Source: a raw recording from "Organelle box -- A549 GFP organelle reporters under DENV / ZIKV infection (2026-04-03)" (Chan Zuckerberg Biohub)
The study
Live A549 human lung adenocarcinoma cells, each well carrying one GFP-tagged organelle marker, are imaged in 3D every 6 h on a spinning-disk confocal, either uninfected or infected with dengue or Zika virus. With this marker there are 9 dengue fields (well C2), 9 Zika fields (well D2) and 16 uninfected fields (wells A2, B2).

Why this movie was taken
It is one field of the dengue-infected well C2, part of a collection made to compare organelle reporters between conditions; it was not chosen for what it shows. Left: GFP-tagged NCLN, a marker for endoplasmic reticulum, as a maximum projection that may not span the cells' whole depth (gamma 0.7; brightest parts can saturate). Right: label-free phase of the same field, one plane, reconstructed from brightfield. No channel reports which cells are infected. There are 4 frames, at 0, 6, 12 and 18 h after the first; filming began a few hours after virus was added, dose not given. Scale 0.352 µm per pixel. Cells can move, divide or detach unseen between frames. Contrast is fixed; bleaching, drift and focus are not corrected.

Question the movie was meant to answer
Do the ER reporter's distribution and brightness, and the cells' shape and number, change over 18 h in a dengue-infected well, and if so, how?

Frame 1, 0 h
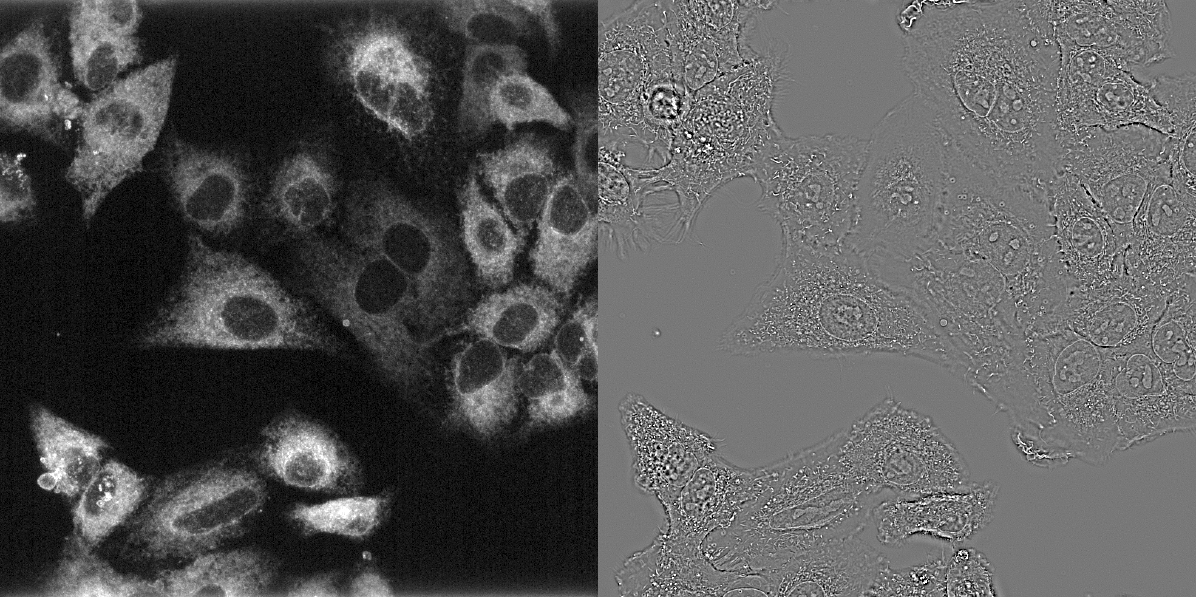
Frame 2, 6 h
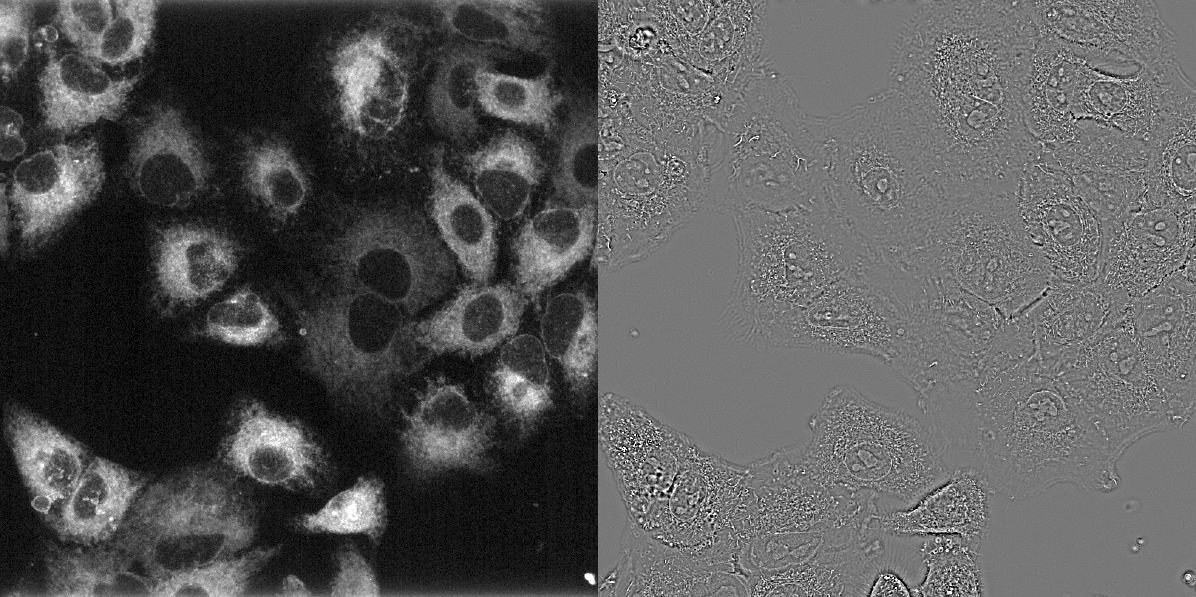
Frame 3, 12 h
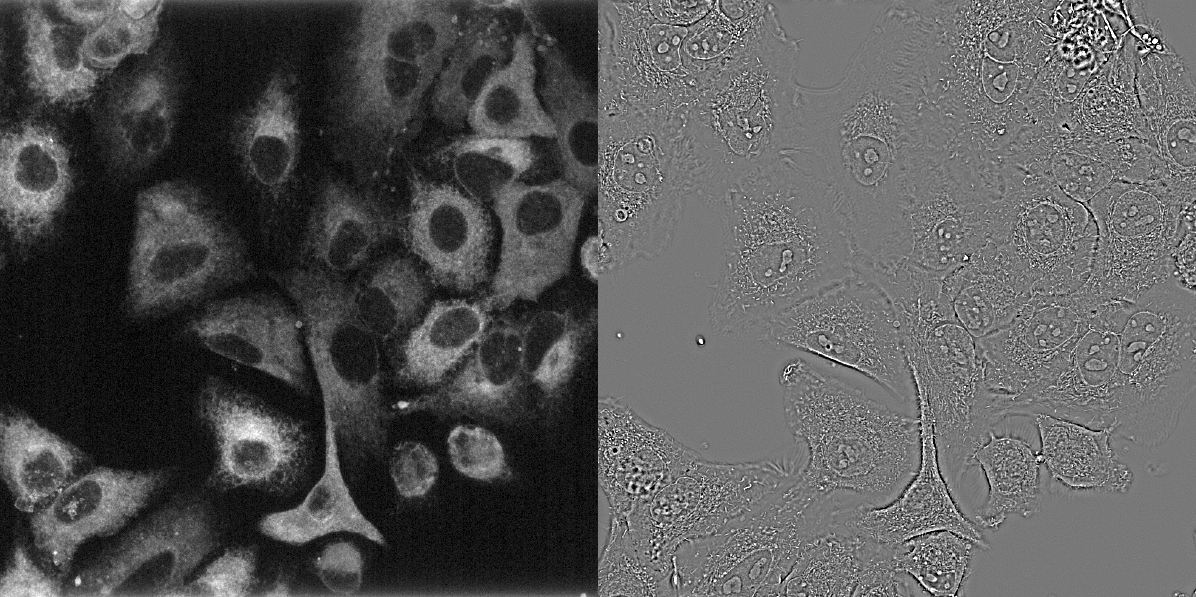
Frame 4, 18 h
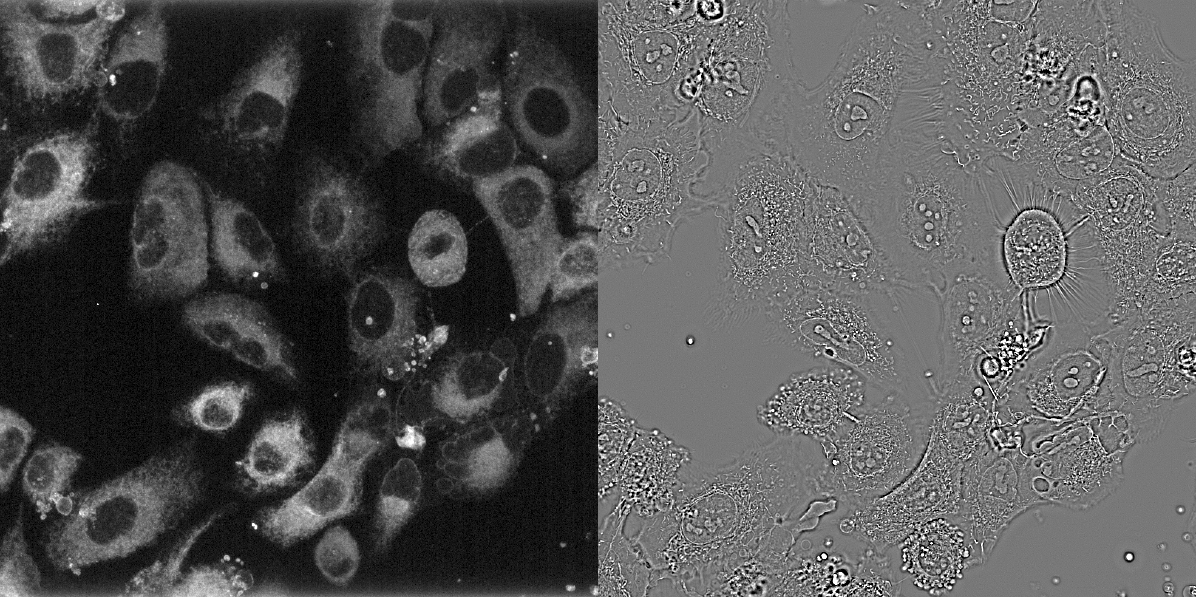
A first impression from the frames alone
Cluster of NCLN-rimmed compartments with the rest of the ER massed to one side. The frames show several rounded, signal-poor compartments with thin NCLN rims, packed together beside a mass of NCLN. A neighbour that may be its sister instead has one intact nucleus and a smooth ER cap. An ER membrane protein on the rims suits swollen ER cisternae, ER-bearing blebs, or a multilobed or micronucleated nucleus after faulty division. Paraptosis-like ER vacuolation is described for Zika (PMC6971992). Applying that to this dengue well is a guess, because infection is unmarked. If the two cells are sisters, their different outcomes would point to something acquired during or after division.

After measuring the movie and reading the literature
Rimmed compartments, probably a fragmented nucleus, beside clumped ER
One cell in a dengue-exposed well has about five small rimmed compartments beside a clump of endoplasmic reticulum; they are probably pieces of an abnormal nucleus, though DNA was not imaged, and similar cells appear in one of two uninfected fields, so nothing ties them to the virus.

What could not be tested comes first: there is no DNA, lamin, membrane or infection label, and no z-stack. What the compartments are, how they formed and whether virus matters are therefore inferences.

Seen: in 1 cell in 1 frame (18 h), about five NCLN-rimmed compartments, 3-7 µm across, lie beside a dense ER mass. A measured ring peak supports 2 of the 5 (A and D); C is weak, and B and E merge into the ER mass, so they rest on the image. Several outlines are also visible in phase.

NCLN is an ER membrane protein and the ER is continuous with the nuclear envelope, so any nucleus appears here as a dark space with a thin rim (established knowledge). I judge most of the compartments to be lobes or micronuclei (about 60%). Two of five interiors equal the neighbour's nucleus (43.0 and 43.7 against 43.9) and one is close (38.8). No other nucleus is visible. About two contain nucleolus-like bodies. In DENV_2, lobed rims beside a bright ER mass contain clear nucleoli. Against this, two of five interiors are about 30% dimmer (30.5 and 29.6), and compartment C is refractile and evenly filled, more like a vacuole or bleb.

The sister idea is possible, not shown. Two compact cells at 12 h meet at a midbody-like knot, but they differ 1.9-fold in total GFP and 1.4-fold in area, and six hours pass unseen.

A viral vacuole reading is not supported by counts. Cells with at least three compartments numbered 5-6 in four virus fields and 2 in two uninfected fields, by partly blind scoring. One of two uninfected fields has clear examples. These numbers cannot exclude a modest excess; each virus has one well, and 28 of 34 fields were not examined.

The ER mass looked denser in DENV_2 and ZIKV_5 than in two uninfected fields, judged unblinded. An automatic score did not back this: uninfected fields were as high or higher at 0 h, only the main field clearly stood out at 18 h, and the score missed visible examples, so it decides nothing.

The maximum projection could merge depths, or add haze that makes an interior look nucleus-like; phase outlines argue against pure overlap but do not exclude it. Gamma was undone before measuring.

ER gathered by the nucleus is published for dengue and Zika, and multilobed, enveloped nuclei for Zika in neural progenitors. What is left as new is one unverified example. The archive's virtual nucleus channel and z-stack, then lamin and NS3 staining with blind counts, would decide it.

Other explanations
(a) Swollen ER cisternae or paraptosis-like vacuoles, about 18% for most of the set. FOR: NCLN rims; C and E dimmer than a nucleus; C refractile. AGAINST: no separate nucleus remains; A and B at nuclear level; nucleoli in look-alikes. A luminal ER marker is needed; not available.
(b) Blebs, retraction or early death, about 15%; plausible for C alone. FOR: debris and thin-walled phase compartments lie next to the cell. AGAINST: the compartments lie within a flat outline whose lamella extends beyond them. A membrane marker is needed; not available.
(c) Overlapping cells or depths merged by the projection, about 7%. AGAINST: several outlines also appear in the single phase plane. Not excluded without the z-stack.
(d) A viral effect on nuclear shape, on top of any of these: not shown. Scored cells were 5-6 in 4 virus fields and 2 in 2 uninfected fields.

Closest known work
Nearest: PMC9093132 (opened, passages): ZIKV-infected human neural progenitors show multilobed nuclei and micronuclei, each wrapped in lamin B1 envelope, from failed mitosis. Same: nuclear form. Differs: Zika, infection-verified; less frequent and severe in U-2 OS, Vero and HEK293; A549 and dengue not in the passages read. Left as new here: only one unverified example in a dengue-exposed A549 well.
PMC10754076 (opened, passages): ZIKV and DENV concentrate host ER into perinuclear main replication compartments. Same: ER mass by the nucleus. Differs: infection known; no nuclear fragmentation in the passages read.
PMC13517270 (opened, passages): ZIKV replication compartment beside the nucleus recruits ER; NS3 alone makes a similar structure. Differs: Zika.
PMC9640912 (opened, passages): live DENV imaging, perinuclear ER signal rises over 20 h. No lobed nuclei in the passages read.
PMC3366941 (opened, passages): DENV-2 ER expansion by 12 h.
PMC6971992 (opened, passages): review of ER-derived vacuoles and paraptosis-like death in Zika, as the first reader said; vacuoles, not nuclei.
PMC11496782 (opened, passages): label-free imaging of JEV-infected Vero cells; nothing matching in the passages read.
PMC5303270, PMC5180086 (not opened; titles and abstract openings): extra centriolar foci and abnormal mitosis in Zika infection.
PMC8035210 (not opened; abstract opening): fate of cells born with nuclear atypia, no virus.

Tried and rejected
Label-hidden tiles (24 quadrants of frame 4, rotated and flipped; one scorer, key read afterwards; partly blind, since whole fields had been seen). Cells with at least 3 rimmed compartments: main 2, DENV_7 0-1, DENV_2 1, ZIKV_5 2, uninfected A2_4 2, uninfected B2_4 0. That is 5-6 cells in 4 virus fields and 2 in 2 uninfected fields: no usable difference. Quadrant edges can cut cells.
Automatic ER polarity and nuclear solidity. Fraction with polarity above 0.75 at 18 h: DENV8 0.32 (n 25), DENV7 0.03 (32), DENV2 0.14 (21), ZIKV5 0.06 (18), uninfected 0.00 (14) and 0.04 (27). At 0 h: 0.20, 0.15, 0.05, 0.20, uninfected 0.33 and 0.25. So uninfected was as high or higher at 0 h, against a simple viral reading, and only the main field stands out clearly at 18 h. Solidity below 0.9 at 18 h: 0.48, 0.28, 0.33, 0.56, uninfected 0.43 and 0.37; no separation. Rejected as a test, because it missed the neighbour's obvious cap and scored the visible DENV_2 caps it found at 0.55 and 0.61, below the cut-off.

